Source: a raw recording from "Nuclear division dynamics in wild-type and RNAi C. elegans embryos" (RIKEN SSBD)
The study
A collection of 3D time-lapse DIC recordings of early C. elegans embryos, either wild type (N2) or with one gene silenced by RNAi, made to measure nuclear division dynamics. This copy of the record lists two rnp-4 RNAi recordings and four wild-type ones.

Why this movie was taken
It is one recording of many, not selected for what it shows, and may be uneventful. It films one embryo after RNAi of rnp-4 (R07E5.14). Imaging is label-free DIC, so there are no fluorescent markers; contrast comes from optical differences within the embryo. The six panels (two rows of three) are six focal planes of the same embryo, 3.5 µm apart, in reading order, so a nucleus can pass from one panel to the next. Scale 0.158 µm per pixel. There are 180 frames, 40 s apart, from 0 to 119.3 min; time since fertilisation is not recorded. Anterior is not marked. How and when the RNAi was given is not stated. Each frame was shrunk and divided by its median brightness, so overall brightness cannot be compared between frames. 26 frames are missing and are black; these gaps are not biological events.

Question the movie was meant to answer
When and where do nuclei divide in an early embryo with rnp-4 silenced, and do timing, position or order differ from wild type?

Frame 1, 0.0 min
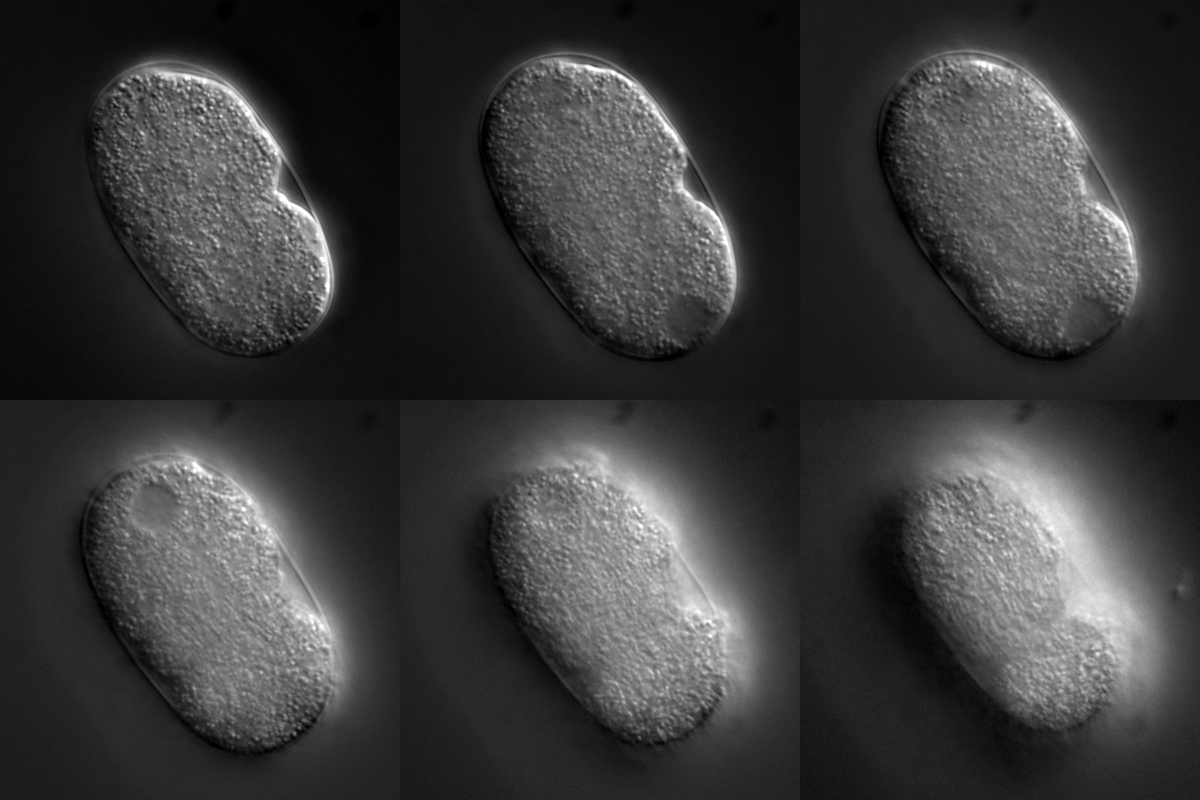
This is a one-cell *C. elegans* embryo in its eggshell, after meiosis and before its first mitosis. Two smooth, granule-free discs, where yolk and other organelles are excluded, are the pronuclei, lying near opposite poles and in different focal planes. Neither has yet migrated to meet the other. The cortex is pinched into a deep furrow on one flank, with no spindle visible, so this is most likely pseudocleavage: actomyosin contraction that accompanies polarisation and normally relaxes without dividing the cell.

In wild type, sperm-derived centrosomes cue polarity and mark the posterior. Microtubules and dynein then bring the pronuclei together, and the joined pair centres and rotates. A posteriorly displaced spindle gives a larger AB and a smaller P1, and AB divides first. Which pole is anterior cannot be settled yet; the direction of pronuclear migration and the daughter sizes should show it.

rnp-4 encodes the Y14 homologue, a core exon-junction-complex protein that binds spliced mRNAs. Its loss could therefore affect division only indirectly, through maternal transcripts or proteins made in the germline. The recording tests whether division timing, position or order changes. So far, two pronuclei and a contractile cortex look compatible with normal development, though knockdown strength is unknown.

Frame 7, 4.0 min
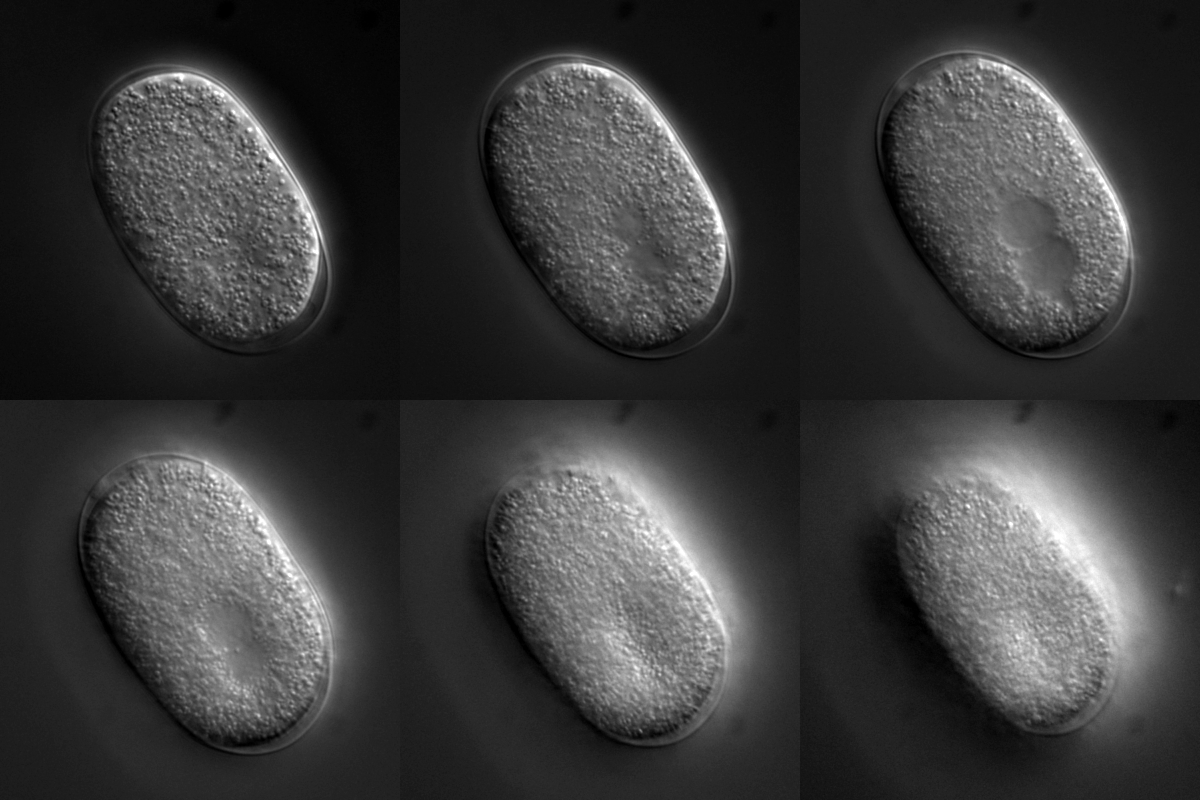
The two pronuclei have met, and the way they met sets the axis. The one that started at the far pole from the meeting site crept inward by only about 5 µm in the first two minutes, then sped up and crossed the middle of the cell between about 2.7 and 4.0 min, covering roughly 7 µm in each 40-s frame. Its partner moved less than half as far overall. By 4.0 min they touch about two-thirds of the way along the embryo. The long-distance traveller is therefore probably the oocyte pronucleus from the anterior, and the other the sperm pronucleus, marking the posterior. The late speed-up fits dynein hauling the oocyte pronucleus along sperm-centrosome microtubules once they reach it, as in wild type.

The furrow was already indenting both flanks by 0.7 min, was deepest at about 2.0–2.7 min, then smoothed out without dividing the cell, confirming pseudocleavage. The relaxed cell has rounded up, opening gaps inside the eggshell at its poles. Both envelopes still look intact, and no spindle is visible. Centration and rotation should follow; nothing yet departs from wild type.

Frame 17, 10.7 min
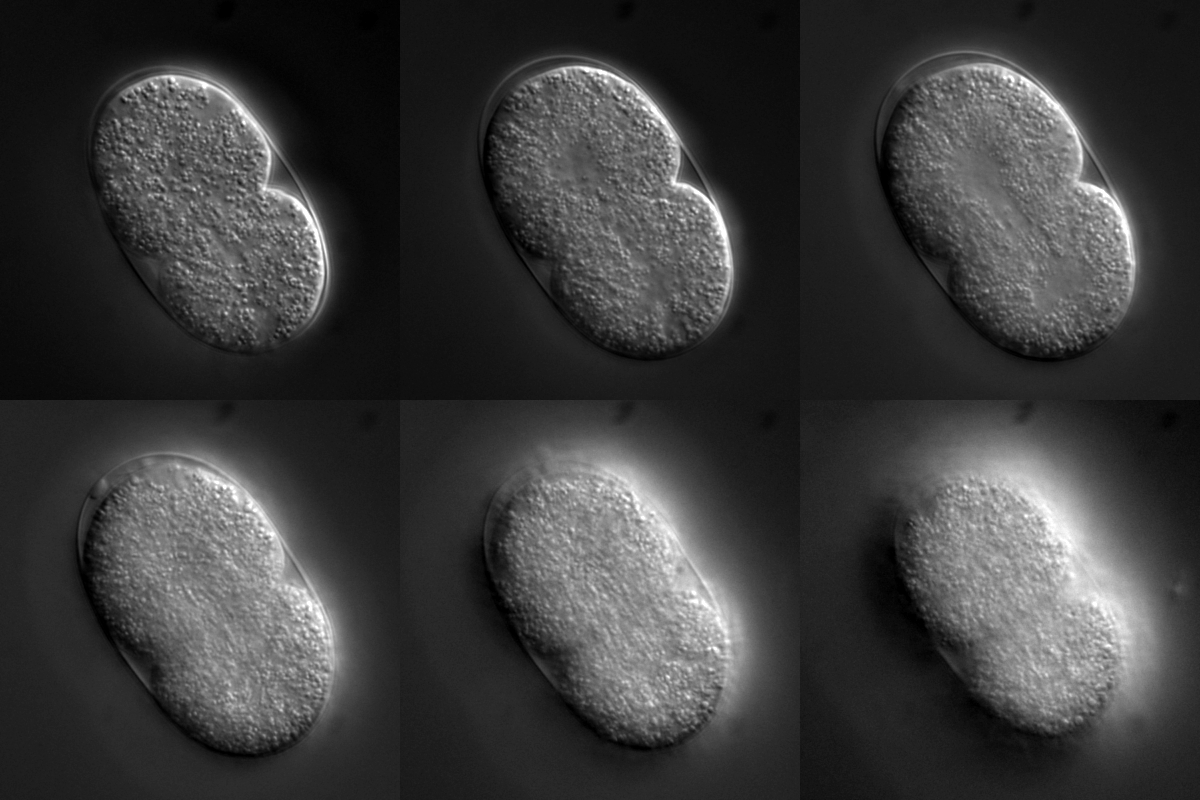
The zygote has completed centration, assembled a spindle and begun its first cytokinesis. By 7.3 min the pronuclear pair has moved from its posterior meeting site to near mid-cell. The clear nuclear outline is gone by 8.7 min, replaced by a granule-poor spindle region along the long axis, so envelope breakdown probably fell between those times. Rotation itself was not resolved.

At 9.3 min the spindle is long and the cortex has no furrow; by 10.7 min two granule-free aster centres lie far apart, with yolk granules streaked around them. This is probably late anaphase to telophase, with cortical dynein pulling the asters apart. The furrow is deep on one flank and shallower on the other, as is common in wild type, where the actomyosin ring often closes asymmetrically.

The furrow plane lies slightly past mid-length toward the inferred posterior, predicting a larger AB and supporting the earlier axis assignment. Spindle assembly and polarity look normal so far; new nuclei are not yet clear.

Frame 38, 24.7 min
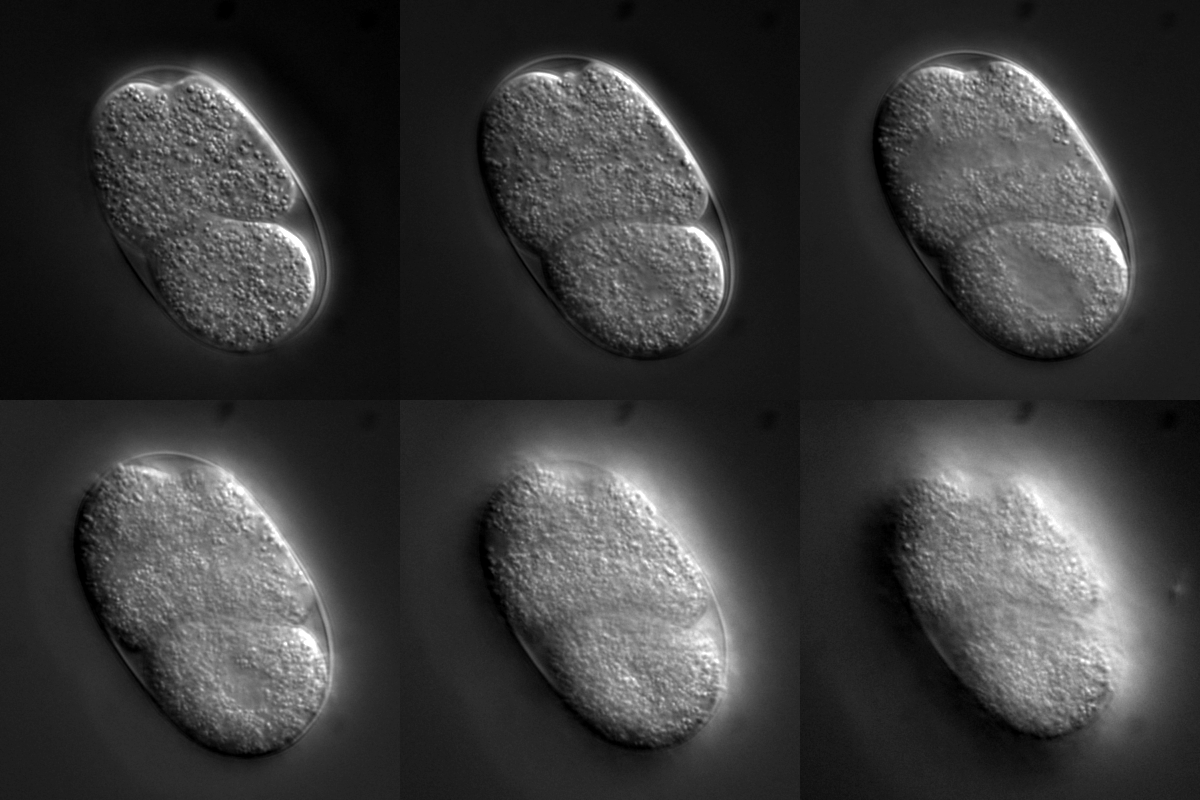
The embryo has completed its first division and entered the next in the wild-type order. AB is larger than P1, confirming the inferred axis. Both cells have re-formed nuclei by 17.3 min, and these swell as interphase proceeds.

By 22.7 min AB's clear nucleus has shrunk to an irregular patch, so its envelope is probably breaking down, while P1's stays large and round and has moved from near the posterior pole toward the cell centre. By 24.7 min AB has an ingressing furrow at its anterior end and a granule-poor band running across the cell, suggesting late anaphase. One flank of AB now extends farther back over P1; spindle elongation in a confining eggshell probably skews the daughters, as in wild type.

P1's clear zone has become oval, roughly along the long axis, suggesting early spindle formation after centrosome rotation, though centrosomes are not resolved. AB's lead and the roughly 14 min between furrows resemble wild type, so rnp-4 RNAi shows no clear effect yet.

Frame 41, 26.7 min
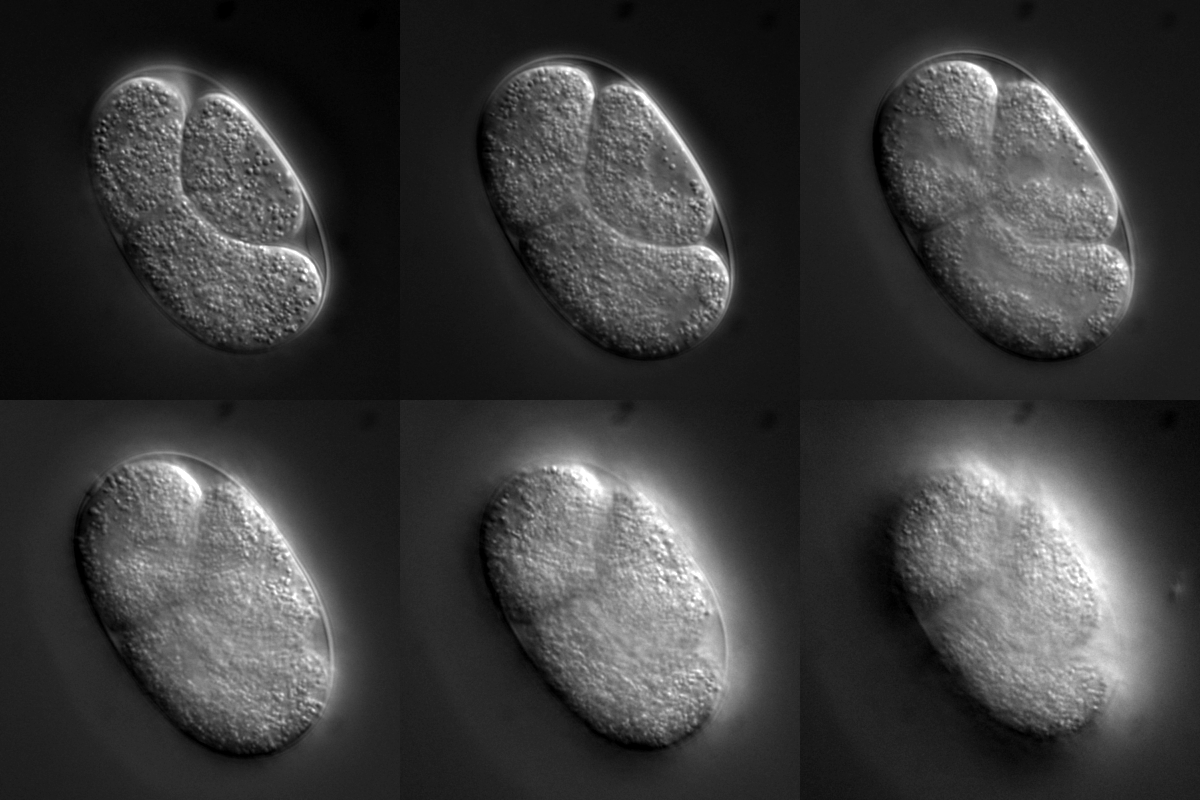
AB has finished, or nearly finished, cytokinesis, while P1 has gone from nuclear breakdown into a mitotic spindle. The AB furrow cut from the anterior cortex toward P1 slowly at first, then quickly. By 26.0 min it had crossed AB in the uppermost plane but only partway at mid-depth, and by 26.7 min it separates the daughters through most planes. Fast closure in one plane first fits an off-centre contractile ring.

The daughter that reaches back over P1 is ABp, marking the future dorsal side, and the one at the anterior end is ABa. P1 has stretched into the space opposite ABp, so the embryo is skewing toward the usual rhomboid, probably through spindle elongation in a tight eggshell.

P1's oval clear zone has lost its outline and become two granule-poor regions, one toward ABa and one toward the posterior. These are probably separating spindle poles at anaphase; no furrow is visible yet. P1's lag of about two minutes behind AB still matches wild type.

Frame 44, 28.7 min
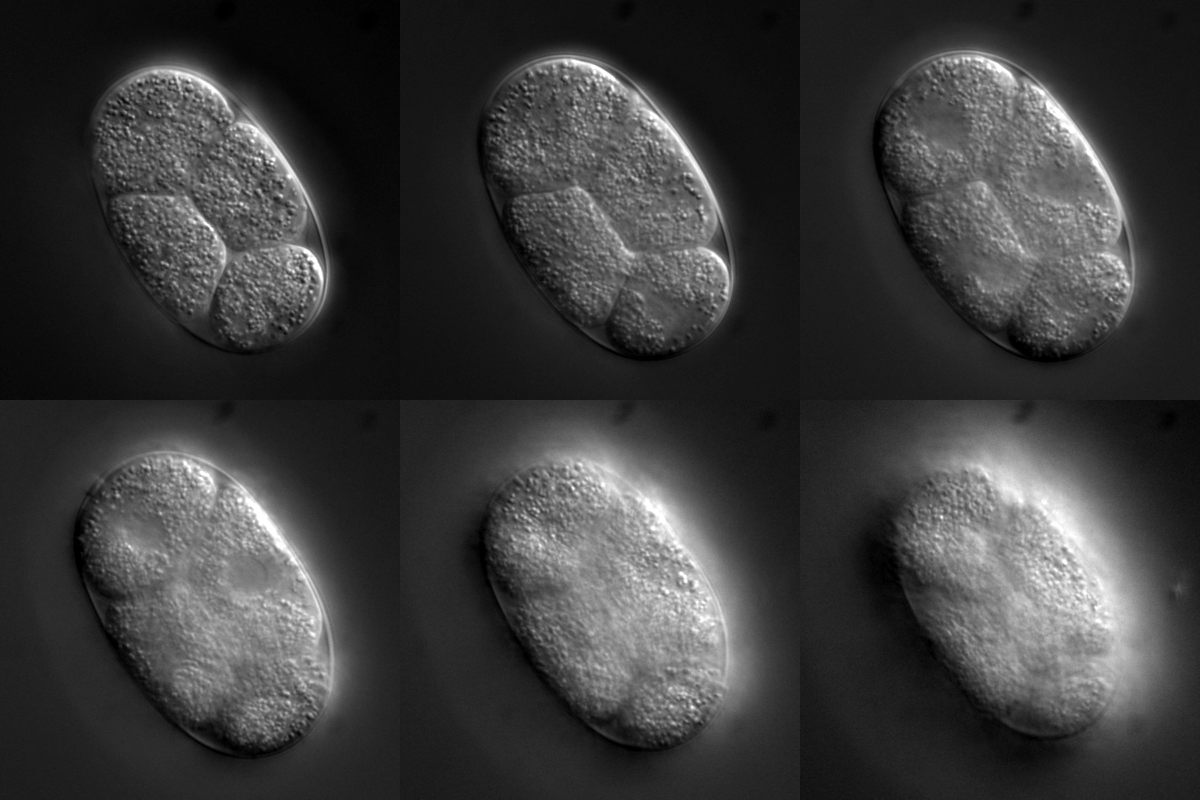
P1 has divided, taking the embryo to four cells in the wild-type arrangement. It had no clear furrow at 27.3 min, but by 28.7 min a membrane separates a larger EMS, on the flank opposite ABp, from a smaller P2 at the posterior pole. The size difference implies that P1 kept its polarity and displaced its spindle posteriorly. P1 cleaved a few minutes after AB, so asynchrony is preserved.

ABa and ABp have relaxed from their rounded, deeply cleft state and spread against each other. Their boundary is now hard to see in the upper planes, but a surface notch and two separate clear patches, probably re-forming nuclei, favour adhesion over furrow regression. Smaller clear areas in EMS and P2 may be nuclei or asters.

P2 touches ABp and EMS but apparently not ABa. In wild type, these contacts let P2 signal to ABp through Notch and to EMS through Wnt. rnp-4 RNAi still shows no clear effect.

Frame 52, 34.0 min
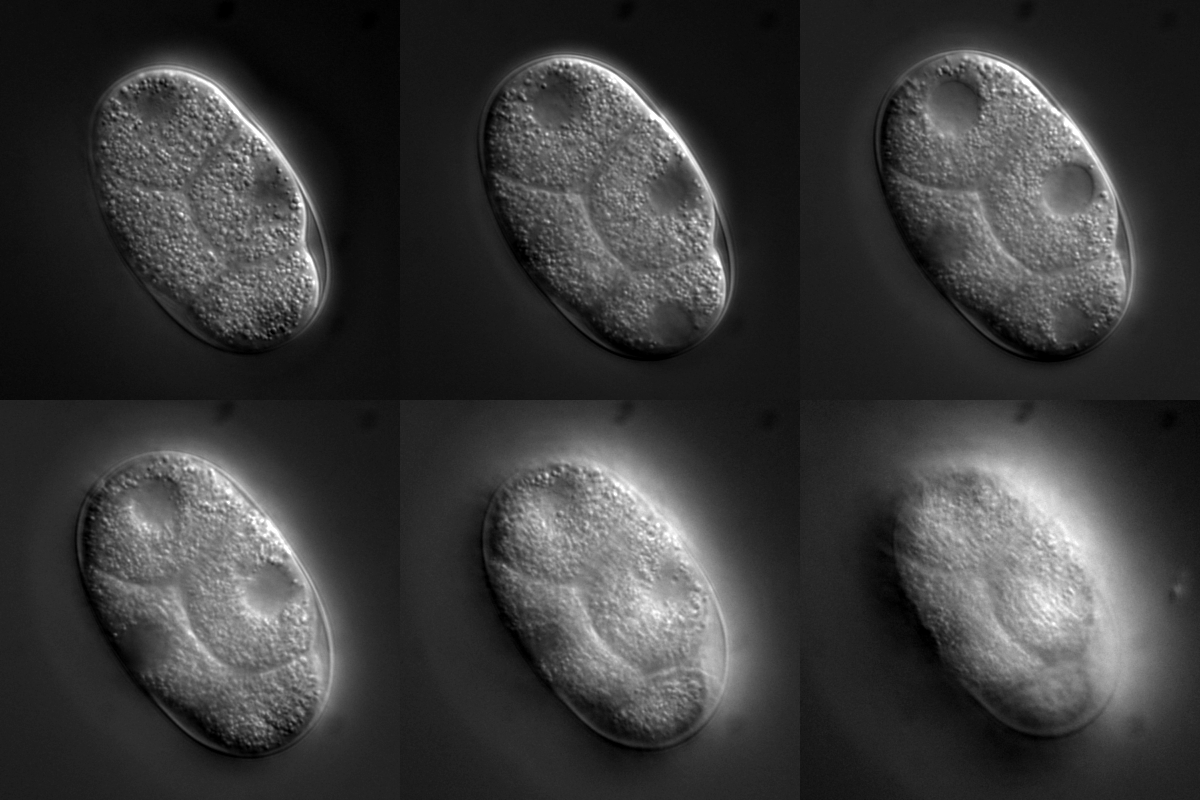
The embryo is between divisions: all four cells have relaxed from cytokinesis, and the ABa and ABp nuclei are enlarging as import refills them. By 34.0 min both are large, sharply outlined, granule-free discs, with no sign of breakdown. P2's nucleus lies near the posterior pole. EMS's is fainter, and its clear patch has shifted from mid-cell toward the outer, presumptive ventral flank.

The ABa–ABp boundary is visible again by 31.3 min and clear by 33.3 min, supporting adhesion rather than furrow regression.

EMS and P2 repeat this sequence a few minutes later. They stayed rounded, with a cleft between them, through 31.3 min; by 33.3 min they had flattened together while ABp bulged into EMS. Falling cortical tension plus cadherin adhesion probably drives this spreading. Their shared boundary is now hard to trace, but separate clear zones argue against fusion.

The AB cells' lead persists, with no clear rnp-4 RNAi effect.

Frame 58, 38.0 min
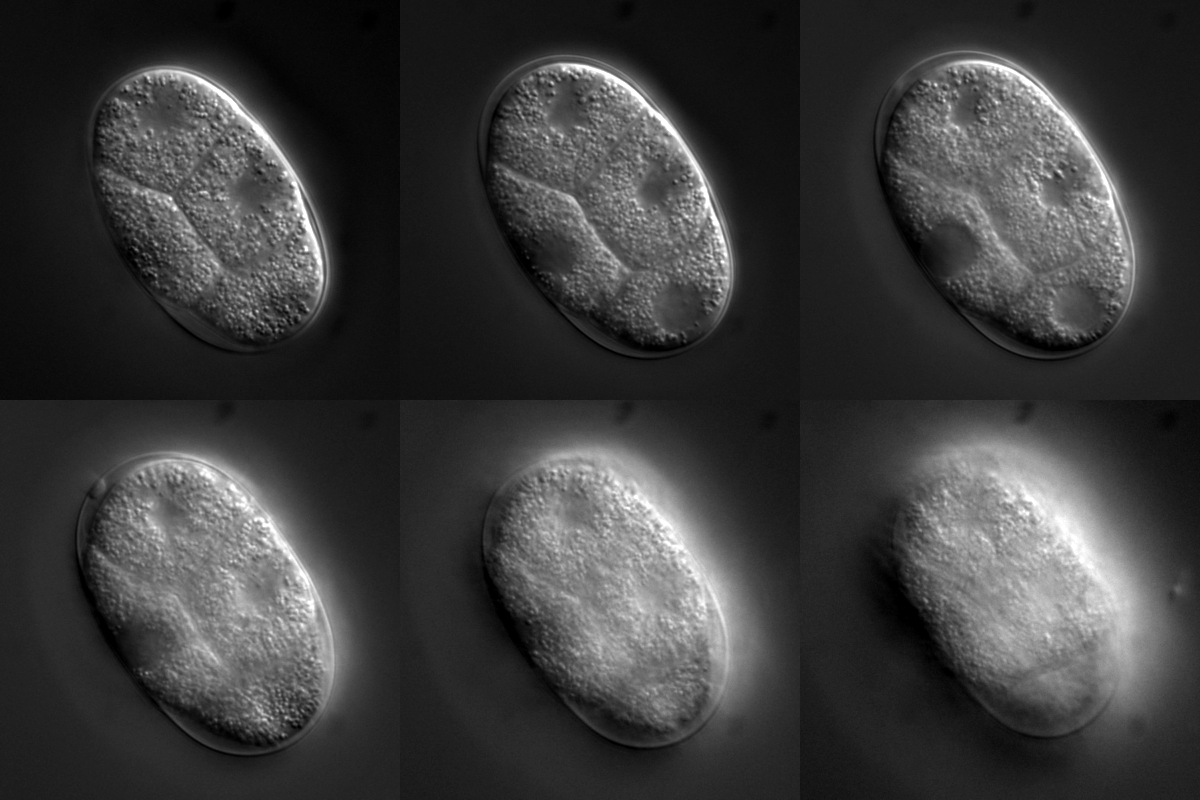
ABa and ABp are entering mitosis together while EMS and P2 stay in interphase, so the AB lineage keeps its lead for another cycle. Both AB nuclei were still sharply outlined discs at 36.0 min. They then shrank, and by 38.0 min each is a small, irregular clear patch with granules crowding in, which suggests the envelopes are breaking down and spindles assembling. No AB furrow is visible. This comes roughly 15 min after AB's own breakdown, consistent with wild-type timing.

The EMS and P2 nuclei are now large, round and clear, still growing or holding in interphase.

Cell contacts have also settled. The dorsal notch between ABp and P2 filled in by about 36 min, and the EMS–P2 boundary is traceable again, which rules out fusion. ABp's bulge into EMS has flattened to a nearly straight interface, probably because tension and adhesion have equalised, although a slight roll or focus shift could contribute. No rnp-4 RNAi effect is evident.

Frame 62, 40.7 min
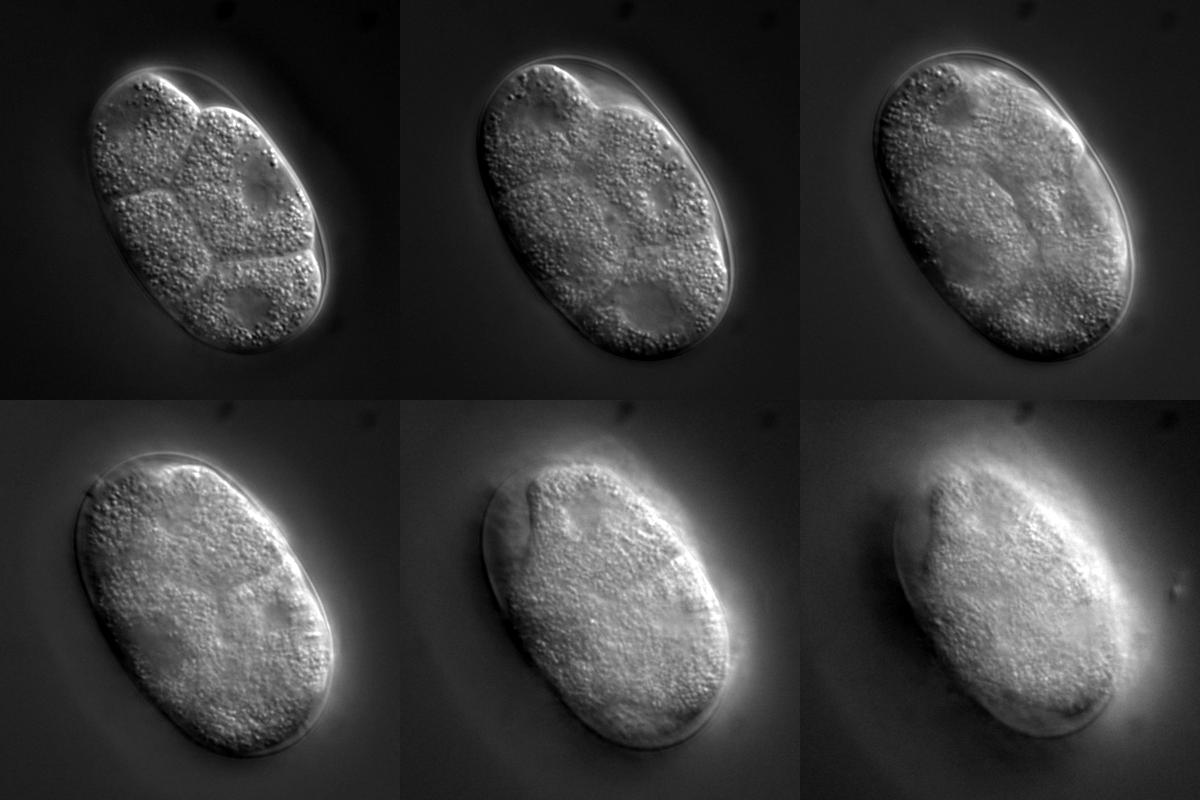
ABa and ABp have gone from nuclear breakdown into probable anaphase or early cytokinesis, with spindles lying roughly left–right, through the stack of focal planes. Clear patches suggesting spindle poles lie in both upper and deeper planes of ABa and ABp. A furrow cutting between them would be seen nearly face-on; the smooth dorsal zone at mid-depth may be such a surface, but complete cleavage cannot be confirmed.

The cells round up, consistent with mitotic cortical tension. The ABa–ABp notch appears by 39.3 min and deepens by 40.7 min. The anterior eggshell gap is dorsal in upper planes but ventral in deeper ones, and the ABa–ABp boundary lies farther posterior at depth. This twist resembles the actomyosin-driven left–right skew of wild-type AB cells, although whole-embryo roll may contribute; handedness depends on the unstated focal order.

P2's nucleus remains round but now lies in higher planes. EMS's has become a diffuse patch by 40.7 min, so breakdown may be beginning. AB still leads; no rnp-4 RNAi effect is evident.

